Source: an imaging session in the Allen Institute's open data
# VIP interneurons in a resting mouse: responses to gaps and pictures that build with repetition

When one picture is left out of a steady series, VIP interneurons in the mouse visual cortex become active. This is often read as a signal of surprise. In the mouse described here, the earliest gaps of the day produced no detectable response. It appeared after about five minutes of pictures and never wore off. It was also twice as large when the same picture had just been shown many times. Most cells had a preferred picture too, but the preference barely showed when that picture arrived and emerged as it repeated. Repetition, which weakens most cortical responses, strengthened these.

The mouse hardly moved. Running usually dominates VIP activity, so its absence exposed a second feature. These cells did not act as one cortex-wide population. On a blank screen two neighbouring visual areas burst together while primary visual cortex largely went its own way, and within areas some zones answered a gap about twice as strongly as others.

## The circuit and the experiment

VIP cells are inhibitory neurons named for the vasoactive intestinal peptide they make. Other work has shown that they mainly inhibit somatostatin interneurons, which in turn inhibit the dendrites of pyramidal cells. An active VIP cell can therefore free nearby pyramidal cells from inhibition. Somatostatin cells inhibit VIP cells in return, and the two have opposite tastes: VIP cells favour faint or small stimuli, somatostatin cells strong or large ones (Millman et al., 2020, eLife). Only VIP cells were recorded here, so everything said about their partners is inference.

Two-photon imaging followed 134 VIP cells carrying the calcium indicator GCaMP6f in a six-month-old female mouse, about 11 times a second. There were 42 cells in primary visual cortex (V1), 34 in the lateral area (LM), 27 in the anterolateral area (AL) and 31 in the anteromedial area (AM). Each area was imaged at one site, at two depths in the upper layers, between 121 and 223 µm. These counts leave out 18 probable duplicates of cells seen at the other depth. Response sizes are given as percent change in fluorescence.

The mouse had been trained to lick for water when a picture changed. On this day the spout was withdrawn and it only watched. For an hour, natural pictures appeared for 0.25 s every 0.75 s, with grey between. Each of eight pictures was typically shown 11 times before another replaced it. On 200 occasions a picture was omitted, which stretched the grey interval from 0.5 to 1.25 s. Five minutes of plain grey came before and after the hour. The pictures were not the training set, but the mouse had seen them in four earlier sessions and had met omissions in eight.

The wheel turned at less than 1 cm/s for 96% of the hour. Unless stated otherwise, omission results come from the 158 omissions that fell well clear of any wheel movement.

## Pictures hold the cells down and gaps release them

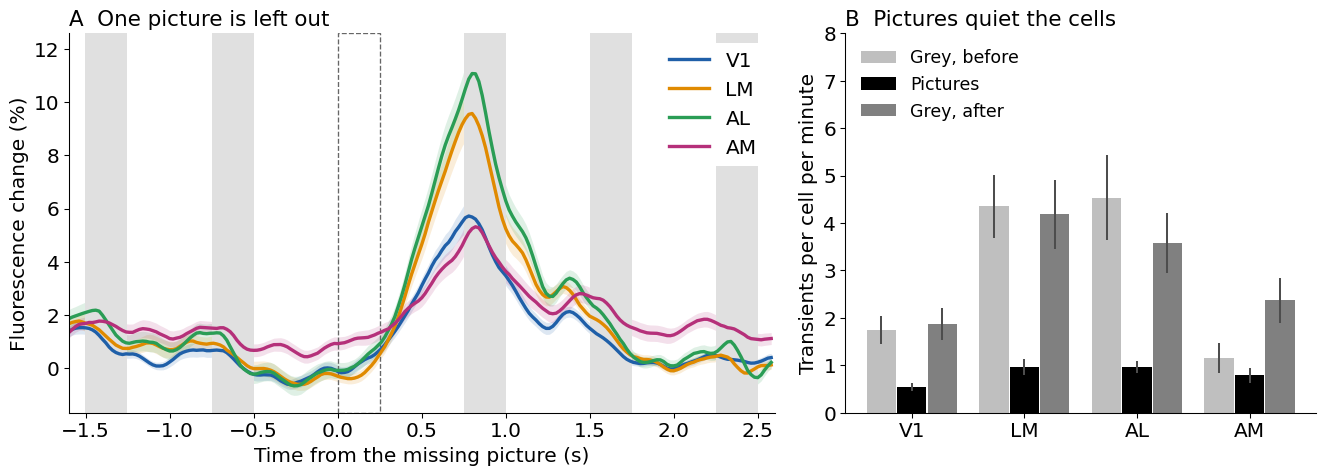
*A: Mean activity around an omission. Grey bars are pictures and the dashed box is the missing one. The slight dip before the gap comes from baseline correction and is not anticipation. B: Calcium transients in the resting mouse. Shading and error bars are standard errors.*

The picture stream suppressed VIP cells, least so in AM. In the resting mouse a cell produced on average 2.8 clear calcium transients per minute on the opening grey screen, 0.8 during the pictures and 2.9 on the closing grey screen. The rate was higher on grey in 121 of 134 cells, and the difference remained at matched pupil size. Within the ordinary cycle, 90 cells were more active at the end of the grey interval than just after the picture. Only two showed the reverse.

An omission raised activity in 116 cells and lowered it in none. Activity reached a fifth of its peak 0.30 to 0.35 s after the picture was due, and peaked at 0.8 s, just as the next picture arrived. The response averaged 9.2% in AL, 8.4% in LM, 4.9% in V1 and 3.5% in AM, which was also the shallowest site. Every AL cell took part, against 18 of 31 in AM. Brain motion was no greater during omissions, and 103 cells still responded after all the glow from surrounding fibres was subtracted.

This is the pattern reported for familiar pictures, whereas new pictures excite VIP cells (Garrett et al., 2020, eLife). By their fifth session, then, these pictures acted as familiar ones, at least under passive viewing. The likely mechanism is release from inhibition that each picture recruits. In keeping with this, the cells that gained most from a long grey screen tended to gain most from an omission (rank correlation 0.50). Electrical recordings in the same task likewise show firing in visual cortex ramping smoothly through the gap, with no step when the picture is due (Nitzan and Buzsáki, 2025, Science Advances).

## The omission response starts late and grows with repetition

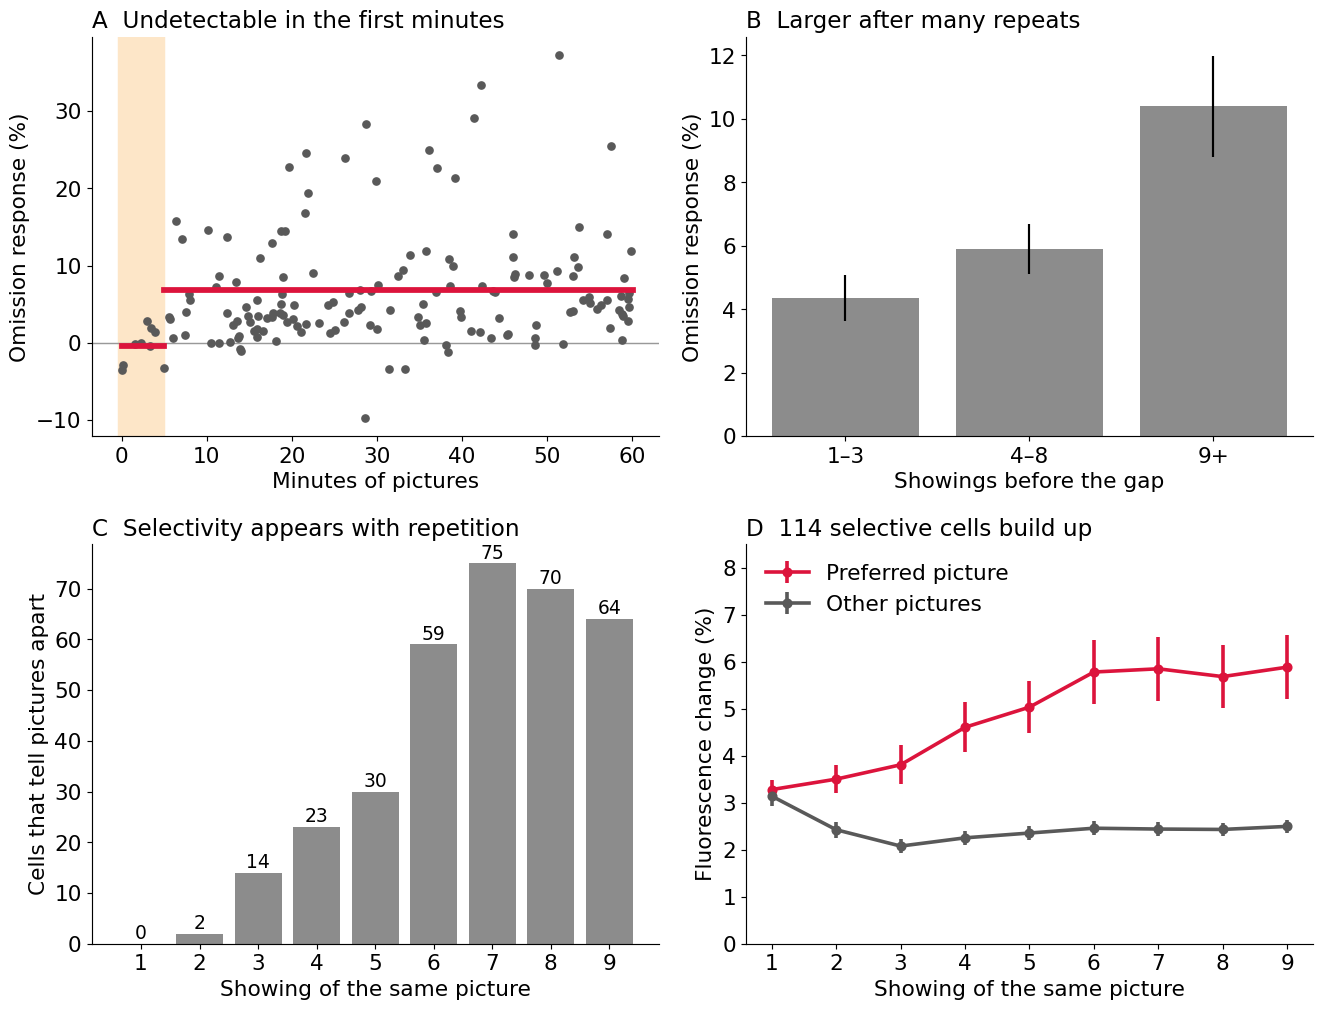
*A: Each dot is the population response to one omission, and red lines are means before and after minute five. B: The same responses, grouped by how often the current picture had been shown. C: Cells, out of 134, that distinguished the pictures at each showing. D: Activity above the quiet baseline, on runs of pictures not used to choose each cell's preference.*

In the first five minutes, nine omissions gave a mean response of −0.5%. From then on the mean was 6.9%. None of the first nine responses rose above the range seen in ordinary picture cycles, whereas 94 of the later 149 did. No later run of nine omissions was as weak as the first. The early sample is small and the five-minute boundary was drawn by eye. Most of the rise came early: minutes 5 to 10 already gave 5.9%, against 7.5% after minute 20, and the later trend was weak (rank correlation 0.17).

The cells were able to respond at the start. They had been bursting on the grey screen moments earlier. Their small rise and fall with each ordinary picture was actually larger in the first five minutes than after minute 20 (0.8% against 0.6%). The pupil was about the same size in the two periods, and the early weakness survived allowing for pupil size, gaze and repetition.

A faster process ran alongside. An omission after one to three showings of a picture gave 4.5%, after four to eight showings 5.8%, and after nine or more 10.2%. This effect was separate from time in the session. It was clearest in V1, where the response went from 2.9% to 8.5%, and was not reliable in AM. Neither the identity of the picture nor the time since the previous omission had a detectable effect on the population response.

Simple release from a fixed inhibition cannot explain this, because the gap was always the same length. One possibility is that the circuit rebuilds an expectation each day and responds more as that expectation firms up. A plainer one is that the inhibition left behind by each picture tires with use, so that VIP cells escape from it sooner. This session cannot separate the two.

## Most cells have a preferred picture, which shows as it repeats

Although the stream as a whole suppressed them, 114 of the 134 cells held a different level of activity for different pictures: 32 in V1, 29 in LM, 24 in AL and 29 in AM. The count was 107 with the fibre signal subtracted and 109 allowing for pupil and gaze. A typical selective cell kept its preferences from the first half hour to the second (correlation 0.61). In AM, 23 of the 29 favoured one of just two pictures.

These preferences took seconds to appear. No cell detectably distinguished the pictures on their first showing, 14 did on the third and 75 on the seventh. On the first showing, selective cells were about as active for their preferred picture as for any other (3.3% against 3.1%). From the sixth showing onward, about four seconds later, they averaged 6.1% for the preferred picture, 2.6% for the others and 1.3% for the least preferred. The shifts were usually small, with the median cell going from 2.6% to 3.9%, but the strongest reached 51%. Lingering calcium probably adds to the delay but is unlikely to be the whole cause, since the estimated influx of new calcium doubled as well. The pupil stayed steady across repeats.

A change of picture did little to excite the population. Only a handful of cells gave a detectable response, and the average over all cells was 0.3%, about a twentieth of the omission response. During the next two showings, activity dipped 0.7 percentage points below its level before the change.

VIP cells in V1 are known to gain strength during seconds of sustained stimulation, while some somatostatin cells weaken (Heintz et al., 2022, Nature Communications). Here the gain depended on the picture and accumulated across grey intervals. A reasonable guess is that each picture drives both excitation and inhibition onto a VIP cell, and that the inhibition adapts faster. A new picture would recruit fresh inhibition and reset the process. That one mechanism could produce the delayed selectivity, the dip after a change, and the larger omission response after many repeats.

## Strong activity comes in rare, shared bursts

On top of these slow shifts, strong firing was sparse. Over the whole picture hour the median cell produced 0.9 transients per minute, counting only those five times larger than its background fluctuation. The middle 80% of cells ranged from 0.2 to 2.1 per minute. A typical transient reached 42% and lasted about three quarters of a second, and one in a hundred exceeded 340%.

For 55% of the hour not one of the 134 was above that threshold, where independent cells would have left only 12% empty. Gaps and movement produced much of this togetherness, and away from both the figures were 64% and 40%. More than a fifth of the cells were active at once for 1.3% of the time, three quarters of it around movement. The moments just after omissions made up 5% of the hour and held 22% of the transients. Periods around movement made up 17% and held 39%.

Although most cells responded to omissions on average, the median cell gave a clear response to only 8% of them. A typical omission recruited 6% of the cells and the most effective recruited 49%. The largest fifth of the responses supplied 56% of the total. Large responses tended to be large in all four areas (rank correlations 0.45 to 0.74), but one omission did not predict the next.

Time in the session, repetition, pupil and gaze together accounted for only about 17% of this variation. The gap probably opens an opportunity, and a fast, widely shared fluctuation in input decides whether a burst follows. Calcium imaging misses isolated spikes, so quiet stretches need not be silent.

## LM and AL burst as a pair

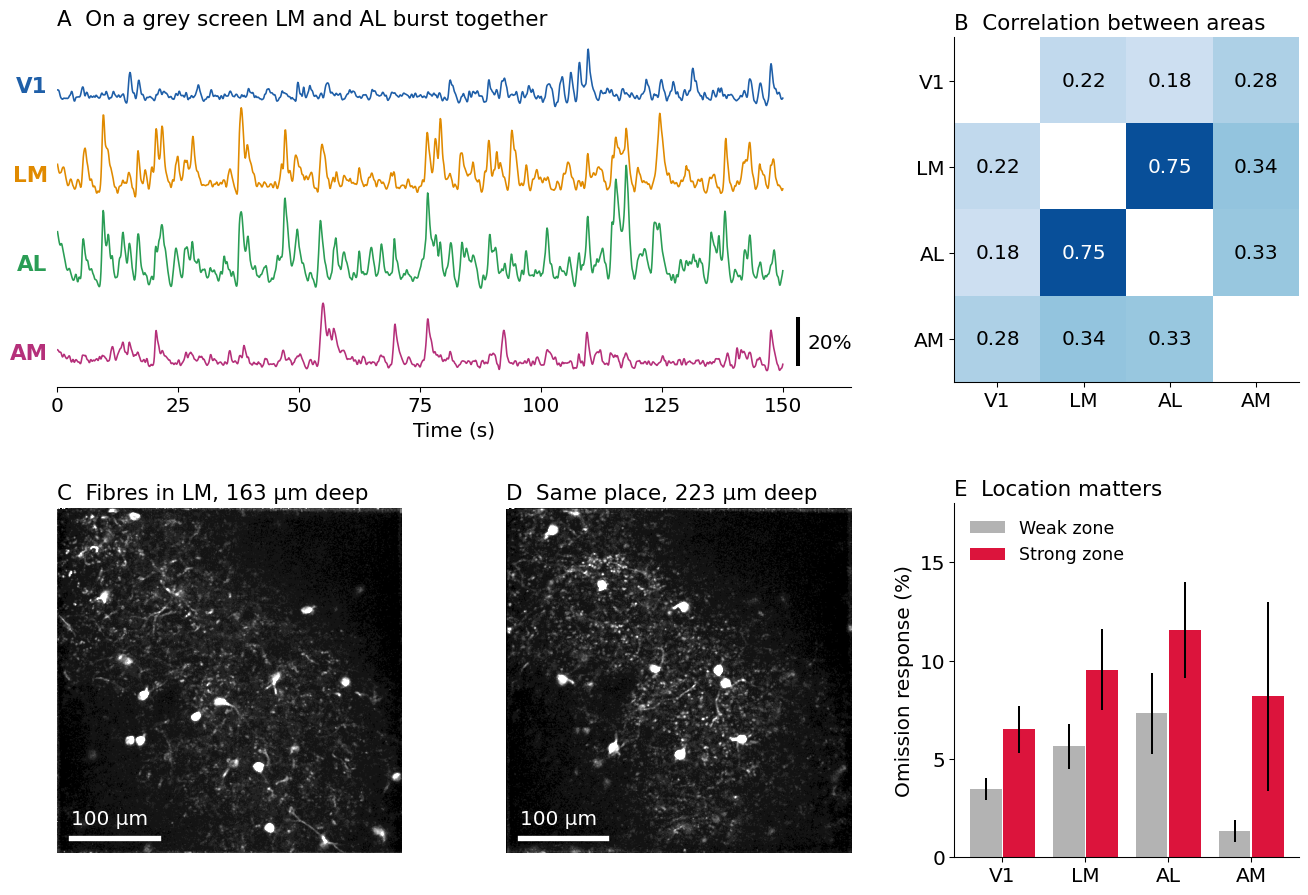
*A: Mean activity of each area during part of the opening grey screen. B: Correlations over both grey periods, with the mouse at rest. C, D: The brightest value each point in LM reached during the session, at two depths. E: Omission responses of cell bodies, in zones defined from fibres at the other depth.*

On the grey screen, VIP cells in LM and AL produced population bursts about ten times a minute, each lasting about a second. The two areas rose and fell together, with a correlation of 0.75 and no lag resolvable at a tenth of a second. That is almost as tight as the coupling between the two depths within either area (0.78 and 0.79). V1 correlated with LM at only 0.22 and with AL at 0.18, and all pairings with AM lay near 0.3.

The pairing appeared in both grey periods, an hour apart (0.77 and 0.73). It remained at 0.70 after allowing for pupil, gaze, wheel and brain motion, and at 0.73 after the glow from surrounding fibres was subtracted. V1 was not simply too noisy to correlate, since its own two depths agreed at 0.66.

V1 joined in under other conditions. Its correlation with LM rose to 0.58 during the pictures, when all areas share the same stimulus, and to 0.70 around movement. A single arousal signal broadcast to all VIP cells would not produce the resting pattern. More probably, VIP cells at rest follow the excitatory network around them, and LM and AL share that activity. The two areas are neighbours, so closeness or matching positions in the visual field may matter more than their identity as areas.

## Some zones answer gaps more strongly than others

Visible VIP fibres were unevenly spread. In LM they formed a diagonal band that lay in the same place at two depths 60 µm apart, which could reflect labelling or optics as well as activity. The omission response also had a layout shared across depth. A cell's response could be partly predicted from those of its neighbours in the other plane (correlation about 0.3, p ≤ 0.01 against shuffled positions).

Strong and weak zones could be marked out in each area from the omission responses of fibres at one depth. On separate omissions, cell bodies at the other depth responded with 8.7% in the strong zones and 4.3% in the weak ones, with 44 cells in each group. The difference had the same sign in all four areas, although it was fragile in AL and rested largely on one cell in AM. It survived subtraction of the fibre signal (6.9% against 3.4%).

Uneven optics could mimic this, and strongly responding fibres did tend to be brighter at rest. However, cell bodies in the two zones were similarly bright, and their responses to movement did not differ detectably. Spontaneous activity was local too. On grey, the correlation between two cells fell from 0.19 at separations of 25 to 75 µm to 0.09 beyond 250 µm.

VIP cells may therefore lift inhibition in patches smaller than the 400 µm field of view. Because these areas map visual space, the zones might correspond to particular parts of the screen. That is a guess, as receptive fields were not measured.

## Movement recruits the cells late

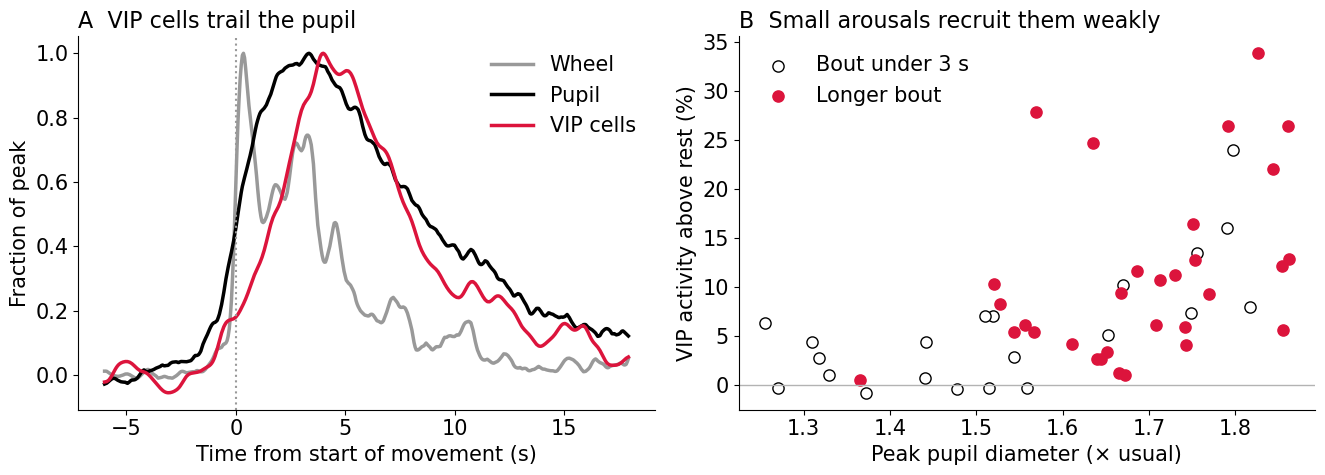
*A: Averages over 52 movement bouts, each curve scaled to its own peak. B: Population activity 1 to 6 s into each bout, against the widest pupil reached.*

The mouse shuffled on the wheel in 52 well-separated bouts during the pictures, for a median of 3.6 s. These bouts excited 91 cells and suppressed seven. The pupil was already halfway to its peak as the wheel began to move. VIP cells reached halfway 1.7 s later, with or without the fibre signal subtracted, and peaked at 4 s.

Modest arousal did little. In 10 bouts the pupil widened to between 1.25 and 1.5 times its usual diameter, and VIP activity rose by a median of 0.9%. In the 42 bouts with a wider pupil it rose by a median of 8.1% and by as much as 34%, although some of these also failed. The larger dilations came with longer bouts, so the two influences cannot be separated.

Brief dilations are known to accompany noradrenergic activity in cortex, and long ones sustained cholinergic activity (Reimer et al., 2016, Nature Communications). A slow accumulation of acetylcholine, which must first overcome the suppression by pictures, would fit both the delay and the need for strong arousal. The cells might instead be following a second surge of movement, about 3 s into the average bout.

Movement did not amplify the omission response. Among omissions after minute five that began from a quiet baseline, those in or near a bout gave 3.4%, against 7.0% at rest. Within rest, by contrast, a wider pupil went with slightly larger responses (rank correlation 0.19). A cell's response to movement said little about its response to gaps (0.21), so the two may arrive by different routes.

## What this adds

Suppression by familiar pictures and activation by gaps are established properties of VIP cells. This one session in one mouse suggests that neither is a fixed reflex. Beneath the suppression, most cells carried a slow signal of which picture was repeating. The activation took minutes to appear, grew with seconds of repetition, favoured particular zones, and came mostly from occasional shared bursts. If VIP cells disinhibit their neighbours here as they do elsewhere, pyramidal cells in a resting animal receive much of that relief in brief episodes, most strongly when a long-unchanged input pauses.

